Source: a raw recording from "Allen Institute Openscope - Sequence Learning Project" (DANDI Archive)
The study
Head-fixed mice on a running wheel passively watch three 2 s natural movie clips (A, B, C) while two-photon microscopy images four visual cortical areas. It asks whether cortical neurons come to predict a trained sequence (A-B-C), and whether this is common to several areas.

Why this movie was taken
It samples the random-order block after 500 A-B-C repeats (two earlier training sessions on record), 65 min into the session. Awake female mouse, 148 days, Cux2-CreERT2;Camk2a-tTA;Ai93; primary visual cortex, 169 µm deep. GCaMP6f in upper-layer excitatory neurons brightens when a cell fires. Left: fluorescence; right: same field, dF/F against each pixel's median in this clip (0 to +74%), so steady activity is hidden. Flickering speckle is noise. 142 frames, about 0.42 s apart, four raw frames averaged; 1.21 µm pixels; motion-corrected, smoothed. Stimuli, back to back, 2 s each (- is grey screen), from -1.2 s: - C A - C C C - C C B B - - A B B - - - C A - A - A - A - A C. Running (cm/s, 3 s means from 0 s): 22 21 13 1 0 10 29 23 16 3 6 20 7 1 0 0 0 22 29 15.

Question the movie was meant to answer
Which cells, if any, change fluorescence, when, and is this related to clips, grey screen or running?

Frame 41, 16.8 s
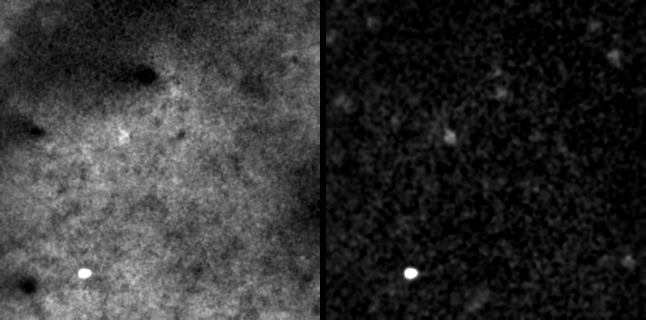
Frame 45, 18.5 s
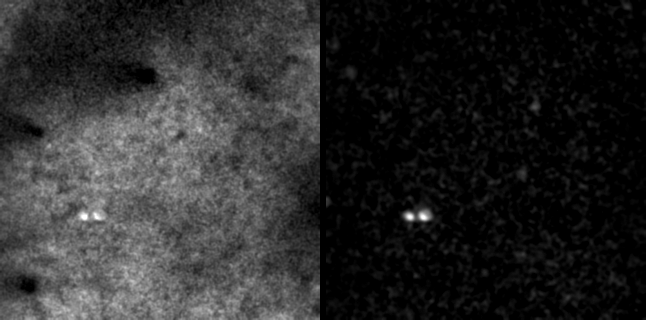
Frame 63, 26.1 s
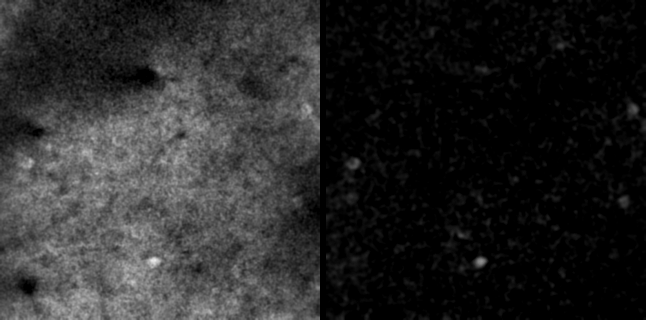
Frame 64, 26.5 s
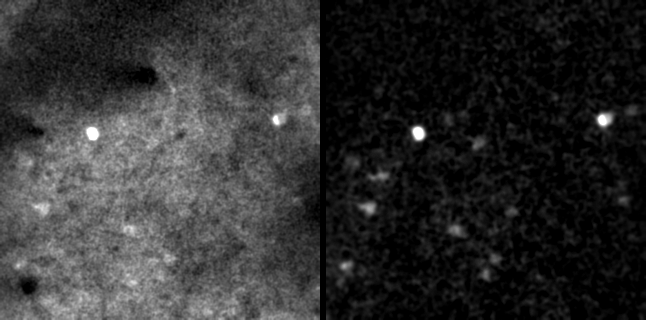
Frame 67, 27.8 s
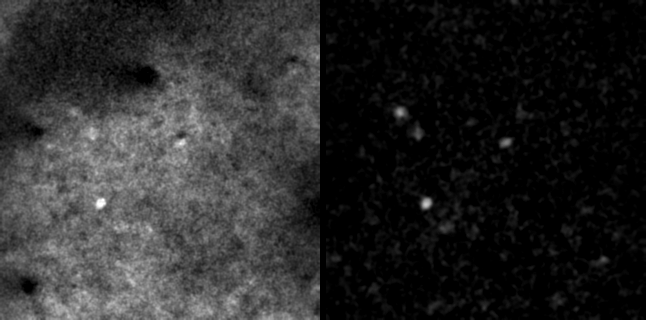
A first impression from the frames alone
A recurring grey-screen assembly bursts three times, about 12 s apart, each during or after slowing. Frames: the left-of-centre neuron bursts in grey at 13.5-15.1, 26.5-26.9 and 38.3-38.7 s. The right-side neuron joins the first two. The central neuron is faint at 26.5 s and saturated at 38.7 s, and the lower central neuron is bright at 26.9 and 38.7 s, so membership overlaps while strength shifts. The haze rises with the second and third events. Running had fallen to 0, from 16 toward 3, and from 7 toward 1 cm/s. Inference: a deceleration or falling-arousal signal, or a recurrent spontaneous event, may recruit a fixed assembly. The events start 0.7 to 3.7 s or more after grey onset, which fits a simple offset response poorly. The later fully stationary greys (43-49 s) lack them, so stillness alone is not enough. Three events cannot establish a rhythm.

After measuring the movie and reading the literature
Four visual neurons sometimes fire together in grey
In one minute of recording, four chosen neurons in one mouse's visual cortex fired in overlapping sets three times while the screen was grey, but only one of them joined all three bursts, and the timing fits slowing of the wheel no better than chance allows.

Upper-layer neurons in mouse visual cortex fire rarely, so several lighting up together is conspicuous. The first reader saw three grey-screen bursts and suggested a fixed assembly driven by slowing or falling arousal. The bursts are real; the explanation does not hold up.

Pupil and eye movement, the sharpest tests of arousal, are not in this movie, and running is known only as three-second means. The claim therefore rests on timing, and the timing is weak. All three bursts fall in or just after slowing, but this mouse is in that state for 55% of the clip, and randomly shifted bursts do as well 13% of the time. The first strong slowing, at 6-12 s, recruits none of the four cells.

Only Left joins all three bursts. Right joins two, Central and Lower central join two, and just 3 of 11 grey periods contain a burst. Left also fires after clip A begins, and Lower central during clip C. The cells were chosen because they coincided; allowing for that, their correlation of 0.48 has p=0.10, and the best triple p=0.70.

Some coordination is nonetheless genuine. The most correlated quads in this minute exceed shuffled data, and within grey alone the four cells stay correlated (0.50, p=0.0003, uncorrected for their selection). That argues against pure chance.

Two more movies show the same field, so the same cells can be followed. Three days earlier the mouse stood still, yet Left, Central and Right fired near one another in grey, and later Left with Lower central. Slowing is therefore not required. Their correlation, 0.23, beats random quads (p=0.005), but not within grey (p=0.14). Five days after the main movie they showed no grey burst: Left fired in clips, Right and Central were silent. Across the whole field, strongly correlated pairs stay somewhat correlated on the other days, and these four do not stand out. A preference for grey is not established: no cell reaches p<0.05 in the main movie, two do three days earlier, none later.

My reading, inferred rather than shown, is variable ongoing co-activity on a partly stable web of correlations. The nearest paper I opened (PMC8376248) already describes such groups in layer 2/3, some lasting weeks and others appearing once. Grey-responsive cells during sequence training (PMC10849505) and mixed running correlations (PMC8967903) are also in print.

Averaging to 0.42 s hides firing order but cannot create the flashes. A one-minute excerpt can create an apparent 12 s spacing and slowing match. Whole sessions would decide.

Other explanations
1. Deceleration or falling arousal, 0.09. FOR: 3 of 3 bursts in, or within one 3 s bin after, slowing. AGAINST: such bins are 55% of the clip; circular-shift p=0.13, strict slowing 2 of 3, p=0.37. The slowing from 13 to 1 cm/s at 6-12 s has no group burst; in rec_16015426 the 46-to-0 drop has none; in stationary rec_16015378 Left, Central and Right, then Left and Lower central, fire close together. This makes slowing unnecessary, not excluded as one trigger; running is known only as 3 s means.
2. Fixed recurrent assembly, 0.15. FOR: within-grey r 0.50; best-quad test; cross-day r 0.23. AGAINST: 1 of 4 common cell; best triple p=0.70; corrected quad p=0.10; Central-Lower r falls from 0.71 to -0.05; Right and Central silent in rec_16015426.
3. Chance coincidence of cells picked afterwards, 0.13. FOR: corrected p=0.10-0.70. AGAINST: cross-day p=0.0017-0.005.
4. Simple offset response, included with shared visual drive in the unassigned remainder (0.01 or more): 3 of 11 greys, delays 0.7-5.5 s from the start of the grey run.
5. Artefact, 0.02. Lateral motion, duplicates and neuropil were checked; brief axial shifts were not. Offset ROIs give r up to 0.20 versus 0.23 on target, at 7 px where they may overlap the cells, so that control is weak. Averaging four raw frames (0.42 s) cannot make separate cells flash together but hides their order and can merge events within 0.42 s; per-clip dF/F baseline and clipping distort size only. The one-minute excerpt may have produced the apparent 12 s spacing and the slowing match.

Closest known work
Nearest: PMC8376248, passages opened, Long-term stability of cortical ensembles. Same: layer 2/3 V1 of awake mice free to run, tracked for days; small co-active groups, some stable with partly changing members, others in one session only; a supplement caption shows neurons tuned to interstimulus periods and others negatively correlated with locomotion. Differs: blue screen and gratings, longer recordings; no slowing-linked bursts in the passages read. Left as new: only that these particular cells do this around grey between movie clips, which is an instance, not a finding.
PMC10849505, passages opened: L2/3 V1 sequence training; grey-responsive cells and temporally specific grey-period activity. Differs: gratings, 800 ms grey, no recurring groups in the passages read.
PMC8967903, passages opened: V1 cells with positive, negative and non-monotonic running correlation. Differs: no stopping events or groups in the passages read.
PMC12021030, abstract only: multi-second quasi-periodic spiking cascades in stationary animals; a lead, not tested.

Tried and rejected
Slowing link: 3 of 3 but p=0.13. Fixed membership: 1 of 4. Haze as marker: equal rises elsewhere. General grey rise: none in 6 movies; main 2.46 active cells per frame in grey versus 3.47 in clips, and rec_16015144 has a grey deficit (p=0.04). Excess of grey-preferring cells: 5 of 72 in main, 4 of 57 in rec_16015378, 1 of 53 in rec_16015426, near the 5% expected. My first version leaned on a weak shared grey preference; this is withdrawn, because the main movie does not show it and its within-grey correlation is not explained by it. Clip A as cause of event 2: A starts at 26.8 s, while Left and Right are already bright in the 26.5 s frame, so unlikely (inference; frame timing 0.42 s). Positive control: neighbour (147,140) fires 1.0-1.3 s into 3 of 3 stationary A clips. Registration near each cell: r 0.72-0.89 in rec_16015378, 0.92-0.96 in rec_16015426, best shift <=1 px, so lost activity there is not lost alignment.

